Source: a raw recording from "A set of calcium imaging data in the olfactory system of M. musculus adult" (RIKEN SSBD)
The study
Two-photon GCaMP imaging in living adult mice of olfactory sensory neurons and mitral/tufted cell dendrites, during controlled nasal airflow and odor presentation. Series vary airflow rate, odor, dilution, and periodic versus continuous airflow.

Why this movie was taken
It is one trial of many, not chosen for its content, and may be uneventful. A tracheotomized mouse receives guaiacol 1:1000 (inferred from the file label) for 12 s, with artificial sniffing, one cycle per 0.6 s (inferred). Stimulus times are not recorded; onset near 55 s is inferred from other sampled trials of the series. The indicator is GCaMP3; the signal is inferred to come from mitral/tufted dendrites in glomeruli of the olfactory bulb. Both panels show the same 398 x 24 µm strip. Top: fluorescence (gray). Bottom: dF/F against the 48-53 s mean: black no change, red +30%, yellow +80%, white +150% or more, blue -25%, cyan -50%. There are 259 frames, 0.108 s apart, each the mean of 3 scans, covering 48.0 to 75.9 s of an 81 s recording. Limits: dF/F is blurred (4 µm), its scale can clip, detector offset is not subtracted, and motion and bleaching are uncorrected. No label identifies individual glomeruli.

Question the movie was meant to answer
Does fluorescence in this strip change around the odor exposure and, if so, where, when and in which direction, and does it follow the sniff cycle?

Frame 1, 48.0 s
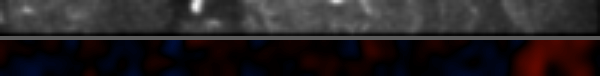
The tissue is the input layer of the olfactory bulb, where axons of sensory neurons sharing one odorant receptor converge on a glomerulus and release glutamate onto the apical tufts of mitral and tufted cells. GCaMP3, probably in those tufts, brightens as calcium enters through glutamate receptors and voltage-gated channels, while periglomerular and short-axon cells restrain the input. Because the trachea is opened, breathing no longer drives nasal airflow; artificial sniffs, probably every 0.6 s, will carry guaiacol to the epithelium. The trial asks which tufts respond, in which direction, and whether their calcium follows each sniff.

At this moment, about 7 s before the inferred odor onset, most dendrites sit near resting calcium: diffuse neuropil with a few compact bright profiles, perhaps somata or thick dendrites, shows only weak, patchy deviations from the baseline mean. The exception is a compartment at one end of the strip, bordered by a curved, brighter rim and probably a single glomerulus, where fluorescence is raised slightly, by roughly 5-12% over much of its area. That could be spontaneous or airflow-driven activity, since olfactory sensory neurons fire with airflow even without odor, partly through mechanosensation (PMC7378796). One frame cannot separate sniff-locked activity from a slower fluctuation or tissue movement.

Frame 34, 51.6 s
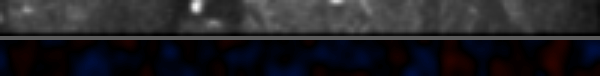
The end compartment already follows the airflow before any odor. Its tuft calcium falls from the initial rise to slightly below its mean by 48.4 s, then rises again near 48.6, 49.3 and 49.9 s, swinging by roughly 8% peak to trough with a period of about 0.6 s, more weakly around 50.5-51 s. That period matches the artificial sniff, so the first elevation was one pulse of a rhythm rather than a burst that ended. Each flow pulse probably excites its sensory axons, through mechanosensitive transduction (described for olfactory sensory neurons, PMC7378796) or trace odor in the air; nothing here separates the two. The broad neuropil at the opposite end does not pulse, and the tissue holds position to well under a micrometer, so movement is an unlikely source.

Between about 50.1 and 51.2 s an oblique bright process, probably a dendrite, takes up calcium along its visible length. Smoothed dF/F reaches 15-20%, and the process itself brightens by up to about 65% without a matching dark flank, while bright profiles nearby stay steady. That favors a spontaneous calcium transient in one process over tissue sliding past a sharp edge. It lasts about 1 s and is unrelated to the sniff period.

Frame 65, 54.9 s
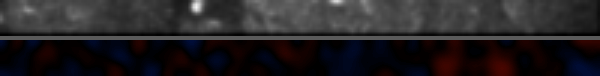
The tufts are still near resting calcium as the inferred odor onset approaches, apart from the compartment beyond the rim, which keeps pulsing with the inferred sniff. Its calcium swings by about 10% peak to trough every 0.6 s, cresting near 51.7, 52.3, 53.0, 53.5, 54.1 and 54.7 s. Readings 5-10% below its mean are the troughs of this rhythm, so they need no inhibition or focus shift. Weaker swings of 3-4% in the neuropil just inside the rim keep similar time; they may be a small airflow response or light scattered from the neighbor. The broad territory shows almost no rhythm, so airflow sensitivity differs between glomeruli.

The broad central neuropil beside the dark gap, probably another glomerulus, brightens by about 5-10% for roughly 0.3 s around 53.2 s, a single weak excursion that could be brief shared input. The oblique process fires a second, smaller transient at 53.9-54.3 s, which strengthens the case for spontaneous activity there.

At 54.9 s two patches inside the rim rise by about 8-9%. They could be the start of an odor response, but earlier flicker nearby reached about half that, so only persistence would make it convincing.

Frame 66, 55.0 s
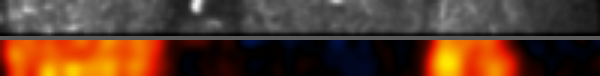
Guaiacol has probably reached the epithelium: two separate territories of mitral/tufted neuropil take up calcium almost together within about 0.1 s. The broad one at the end opposite the rimmed compartment, roughly 100 µm across and flat at 54.9 s, is now up by about 40-75%. The narrower one, about 60 µm wide just inside the curved rim, reaches roughly 80% in its strongest part. Its two patches at 54.9 s now look like the start of this rise, giving it perhaps a one-frame lead.

Such steep, territory-wide rises fit synchronous glutamate release from sensory axons. In other work, external tufted cells and electrical coupling between tufts amplify such input within a glomerulus. The neuropil between the two territories and the compartment beyond the rim stay near baseline, and bright profiles hold position, which argues against movement or a global brightness change. Each territory is probably one glomerulus, or two for the broad one, whose receptors detect guaiacol. The rise begins about 0.3 s after the last crest of the airflow rhythm beyond the rim, near its trough, as expected if the next inhalation carried the first guaiacol.

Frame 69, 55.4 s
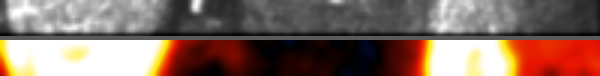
Guaiacol drive now recruits the two territories strongly, and a third compartment joins them late. In both early territories, tuft calcium climbs from the first step at 55.0 s to roughly 100% or more at 55.1 s and largely exceeds the 150% ceiling by 55.2 s. Fluorescence then gains little by 55.4 s, so most of the rise fits within one inferred sniff. This slowing may reflect input waning as the inhalation ends, adaptation or presynaptic inhibition, while GCaMP3's slow kinetics blur the true calcium peak.

The compartment beyond the rim was flat at 55.0 s, then rises to about 12%, 23% and 30% in successive frames and levels off by 55.4 s. Its rise reaches the far end without fading with distance, which argues against mere scattered light from its neighbor. Before odor it already pulsed with airflow by about 10%, so this larger step probably adds a guaiacol response to its own sniff response. Its lag of about 0.1 s fits a glomerulus with weaker receptor affinity or slower recruitment. The central neuropil stays near rest, so activation is glomerulus-selective, with no clear inhibition there.

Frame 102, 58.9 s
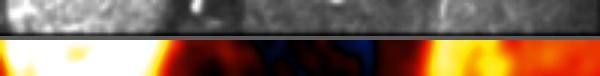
Guaiacol drive now pulses with the sniff, and the responders split: the broad glomerular territory holds its calcium while the narrower one loses it under what is probably continuing odor. The broad tufts dip and refill about every 0.6 s, most visibly where troughs drop below the 150% ceiling; in raw fluorescence the swing is about a quarter of the response. The compartment beyond the rim swings between roughly 25% and 45% at the same period around a steady mean near 35%. Repeated over six cycles in separate glomeruli without matching tissue movement, this rhythm is strong evidence that each inhalation renews glutamate release.

The narrow territory shows little rhythm on its first plateau, then starts down near 56.4 s in raw fluorescence, leaves the ceiling around 57.1 s and descends in sniff-spaced steps to about 80-100% by 58.9 s. Its half nearer the rim drops first. Bleaching or a general loss of odor would not easily spare the broad territory, so the decline probably reflects glomerulus-specific adaptation of its sensory neurons, or presynaptic or lateral inhibition. Central neuropil stays within a few percent of baseline; the small negative patches lie along bright processes or profiles, and are not convincing inhibition.

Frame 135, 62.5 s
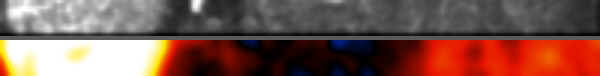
The narrow glomerular territory keeps losing its guaiacol response while odor, by the inferred timing, is still on. Its tuft calcium descends as a staircase: each inhalation lifts it briefly, but successive crests shrink from about 90% at 59.2 s to 70% at 60.0 s and 48% at 61.2 s, reaching 30% by 62.5 s, where it is hard to distinguish from the weak compartment beyond the rim. The fade follows a time constant near 3 s, far slower than GCaMP3's own decay, so excitation per sniff is probably fading, through receptor-neuron adaptation or presynaptic GABA-B inhibition.

The other two responders keep the inferred sniff rhythm. The broad territory returns close to the ceiling with each inhalation, so odor delivery has probably not failed, but its troughs deepen from about 125% to 115% and its mean raw signal slips by several percent. The compartment beyond the rim swings between about 23% and 40%. The narrow tufts crest about 0.1 s before the broad ones and 0.15 s before those beyond the rim, so each glomerulus keeps its own sniff phase.

A negative patch of about 10-15% develops over one bright profile. Neuropil beside it is slightly raised and another bright profile brightens as it dims, so a slow tissue shift explains it better than lateral inhibition.

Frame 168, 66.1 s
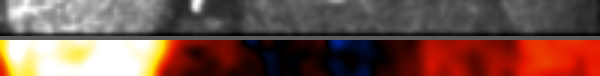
The narrow glomerular territory has lost most of its guaiacol response before the inferred odor end near 67 s. Its tuft calcium slides from about 30% at 62.5 s to roughly 20% at 66.1 s, with sniff-spaced ripples of only about 5%. The compartment beyond the rim shows no comparable decline: it swings between about 25% and 50% with every inhalation around a steady mean near 37%, so the initially weaker responder is now the stronger one and the rim again marks a sharp boundary. That divergence supports two separate glomeruli and a fade specific to the narrow one, probably through receptor-neuron adaptation or presynaptic inhibition, rather than weakening odor delivery.

The broad territory also follows each inhalation, refilling almost to the 150% ceiling and draining to about 105-115% between. Its troughs are deeper than early in the odor and its mean raw response is about a fifth lower than at its first plateau, so it adapts modestly too, though far less than the narrow one. Six cycles in step with the inferred 0.6 s sniff make inhalation-by-inhalation drive hard to doubt.

Central negative patches recur over the same bright profile and oblique process while the surrounding neuropil stays a few percent above baseline; a small baseline or position shift suffices.

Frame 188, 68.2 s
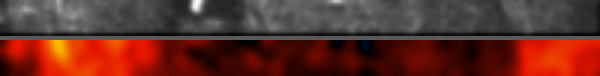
The end of guaiacol drive, inferred near 67 s, probably lets the broad glomerular territory empty its calcium. It drains to about 103% at 66.5 s and refills to 143% at 66.7 s, as in any sniff cycle, but the refill due near 67.3 s never comes. Its tufts fall to about 90% at 67.1 s, 47% at 67.5 s and 35-40% by 67.8 s, a time constant near 0.5 s. That speed approaches GCaMP3's own decay, so glutamate release probably stopped abruptly between two inhalations, unlike the narrow territory's slow fade, now at about 5-15%.

The compartment beyond the rim shares the last refill, to about 50%, then persists at 35-45% with a weaker rhythm, perhaps through lingering odor, prolonged tuft firing or airflow sensitivity.

As the broad response collapses, the whole central neuropil rises gently, from about 0-2% to 7-9% by 68.1 s. The timing fits release from lateral inhibition, but a similar small rise occurred before odor, near 53.2 s, so a spontaneous fluctuation is possible. The negative readings over the bright profile lessen within this general rise.

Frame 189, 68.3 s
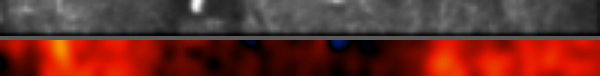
The narrow glomerular territory abruptly takes up calcium again, after its guaiacol response had faded and more than 1 s after the inferred odor end. Its tufts jump within about 0.1 s from roughly 5-10% to 25-45%, across nearly the whole territory and most strongly near its inner edge. Bright profiles hold position, and the compartment beyond the rim eases to about 30%, which argues against movement. The broad territory still drifts down and central neuropil remains near rest, so this is not a general brightening.

Such a steep, territory-wide rise suggests synchronous excitation of one glomerulus. It starts at the phase of the 0.6 s cycle where this territory rose during odor, so an inhalation probably triggered it. As odor clears, receptor neurons may recover from adaptation or presynaptic inhibition may lift, letting residual odor or airflow excite the tufts again; leftover odor in or near the nose is known to drive tufts just after stimulation in a similar preparation (PMC6597857). Spontaneous external tufted cell bursting is another possibility, but it would match the sniff phase only by chance. Either way, the earlier fade left these tufts able to respond.

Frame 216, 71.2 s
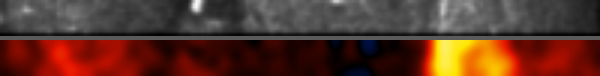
The narrow glomerular territory builds a strong second response seconds after the inferred odor end, one inhalation at a time. Its tuft calcium crests at about 49% at 68.4 s, 80% at 69.1 s, 99% at 69.6 s and 104-107% at 70.3 and 70.8 s, draining to about 25%, 45% and then 60% between. The drop to about 70% at 71.2 s is the trough of one such cycle, not an easing. These pulses keep the sniff phase they had during odor, so repeated sensory input, not a self-sustained tuft burst, probably drives them. The receptor neurons were perhaps adapted, or in depolarization block (known for strong odors elsewhere), and resume firing as guaiacol clears. This territory's slight lead at onset would fit a sensitive receptor that still detects residual odor; relief from presynaptic inhibition remains possible.

The other responders keep emptying. The broad territory drifts from about 35% to 25%, with small sniff-spaced pulses that were absent before odor, which fits some guaiacol still reaching its receptors. The compartment beyond the rim drops from about 35-40% to 17% and its own rhythm nearly disappears. Central neuropil stays a few percent above baseline.

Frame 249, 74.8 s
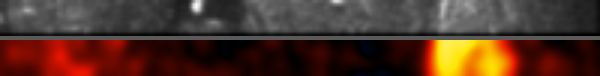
The narrow glomerular territory sustains its second response, now more than 6 s after it began at 68.3 s, while the compartment beyond the rim returns toward rest. Every inhalation drives its tufts from about 65-80% up to 105-115% and lets them drain again, six cycles in a row, while the mean creeps up only slightly. Because this far outlasts GCaMP3's decay and keeps the inferred sniff period, sensory input must be renewed each cycle, which makes a spontaneous burst unlikely. A sensitive receptor driven by residual guaiacol or airflow after recovering from adaptation or block fits best. The strongest zone near the inner edge, the outer focus and the weaker strip between them all persist, probably reflecting uneven tuft activation or resting fluorescence.

Beyond the rim, calcium drops from about 20% to 5-10%, and its rhythm is now only about 3% peak to trough, against 8-10% before odor: the airflow response there is weaker, not just the odor response, perhaps through adaptation. The broad territory lingers at 15-35% with pulses of about 13% peak to trough that it lacked before odor, so lingering guaiacol, rather than airflow alone, probably drives it. Central neuropil stays a few percent above baseline with small fluctuations.

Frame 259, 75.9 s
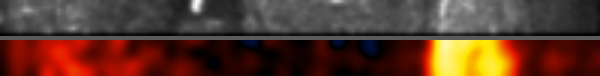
The narrow glomerular territory continues its sniff-locked second response to the last frame. Its tuft calcium climbs from about 70% at 74.8 s to 113% at 75.0-75.1 s, sinks to about 73% by 75.4 s, reaches 113% again at 75.65 s and is falling at 75.9 s. The equal crests show no sign that the drive is ending. Each flow pulse probably triggers synchronous glutamate release, while GCaMP3's slow decay sums the pulses into a plateau. Profiles hold position and neighbors do not pulse as strongly, so movement is unlikely. Repeated drive at the inferred sniff period favors residual guaiacol or airflow on recovered receptor neurons over purely internal rebound firing.

The broad territory pulses too, from about 13% to 29% at 75.1-75.2 s and, after a trough near 15%, to about 24% at 75.8 s, cresting roughly 0.1 s after the narrow one as it did during odor. Different delays within one sniff are a known feature of the bulb's output and may reflect receptor affinity, airflow path or local inhibition. The compartment beyond the rim stays near 3-10% with little of its former rhythm, and the central neuropil is near rest.

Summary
In each glomerulus, receptor-matched sensory axons excite mitral/tufted dendrites, and GCaMP3 probably reports the resulting dendritic calcium while local inhibition shapes it. Before odor, most neuropil rested, but the compartment beyond the curved rim already pulsed by about 8-10% every 0.6 s, probably with airflow.

At about 55.0 s, two separate territories, broad and narrow, rose steeply and largely exceeded 150% by 55.2 s. The compartment beyond the rim followed about 0.1 s later and settled near 35%. During the inferred odor, all three pulsed with the sniff. The broad territory swung between the ceiling and a trough that deepened to about 105%, the narrow one faded with a time constant near 3 s to about 20% by 66.1 s, and the weak compartment swung between 25% and 50%.

Around 67 s, the broad territory missed its next refill and collapsed within about a second, probably as odor ended. At 68.3 s the narrow territory rose again, built up pulse by pulse to crests near 105-115%, and was still pulsing at the end. Central neuropil stayed within about 10% of rest, so the activity was glomerulus-selective, with adaptation or presynaptic inhibition probably shaping each time course.

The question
The movie answers it. Fluorescence increases around the inferred exposure in three compartments, with onset at 54.9-55.4 s; 55.0 s shows the two early territories and 62.5 s their divergence. The broad response falls at 66.8-68.2 s, and the narrow one returns from 68.3 s. No decrease is convincing: the small negative readings lie over a bright profile that dims as another brightens, as in a slow tissue shift, and over a process whose own transient raised the reference.

The signal follows the sniff cycle. A 0.60 s rhythm is present beyond the rim before odor, in all three responders during odor, and in the narrow and broad territories afterward, with no comparable tissue movement. During odor the narrow territory crests about 0.1 s before the broad one and 0.15 s before the compartment beyond the rim. Neither flow nor odor timing was recorded, so phase relative to inhalation is unknown, and clipping hides part of the rhythm near the ceiling.

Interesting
1. The narrow territory's second response, lasting over 7 s after the inferred odor end, could mean sensitive receptor neurons recovered from adaptation or depolarization block while guaiacol lingered, or that presynaptic inhibition was released. It keeps the sniff phase it had during odor, and the broad territory gains a rhythm it lacked before, so inhaled drive, probably residual guaiacol, is likely. The event is clear, its cause uncertain. Test repeats, weaker dilutions, measured odor clearance and sensory-axon calcium; GABA-B blockade would probe presynaptic inhibition.

2. Under the same odor, the narrow territory loses about nine tenths of its response while the broad one loses about a fifth. This suggests glomerulus-specific adaptation or inhibition, so the relative pattern of active glomeruli changes during exposure. I am confident of the difference, less so of its size, because the indicator may saturate. Use a lower-affinity indicator and image axons and tufts together.

3. The compartment beyond the rim pulses with airflow before odor, responds weakly to guaiacol, and has lost most of its airflow rhythm afterward. It could be an airflow-sensitive glomerulus with low guaiacol affinity that adapts. The rhythm is clear over about 11 pre-odor cycles; mechanical drive versus trace odor is not resolved. Test clean-air trials at several flow rates, with flow stopped, and across guaiacol concentrations.

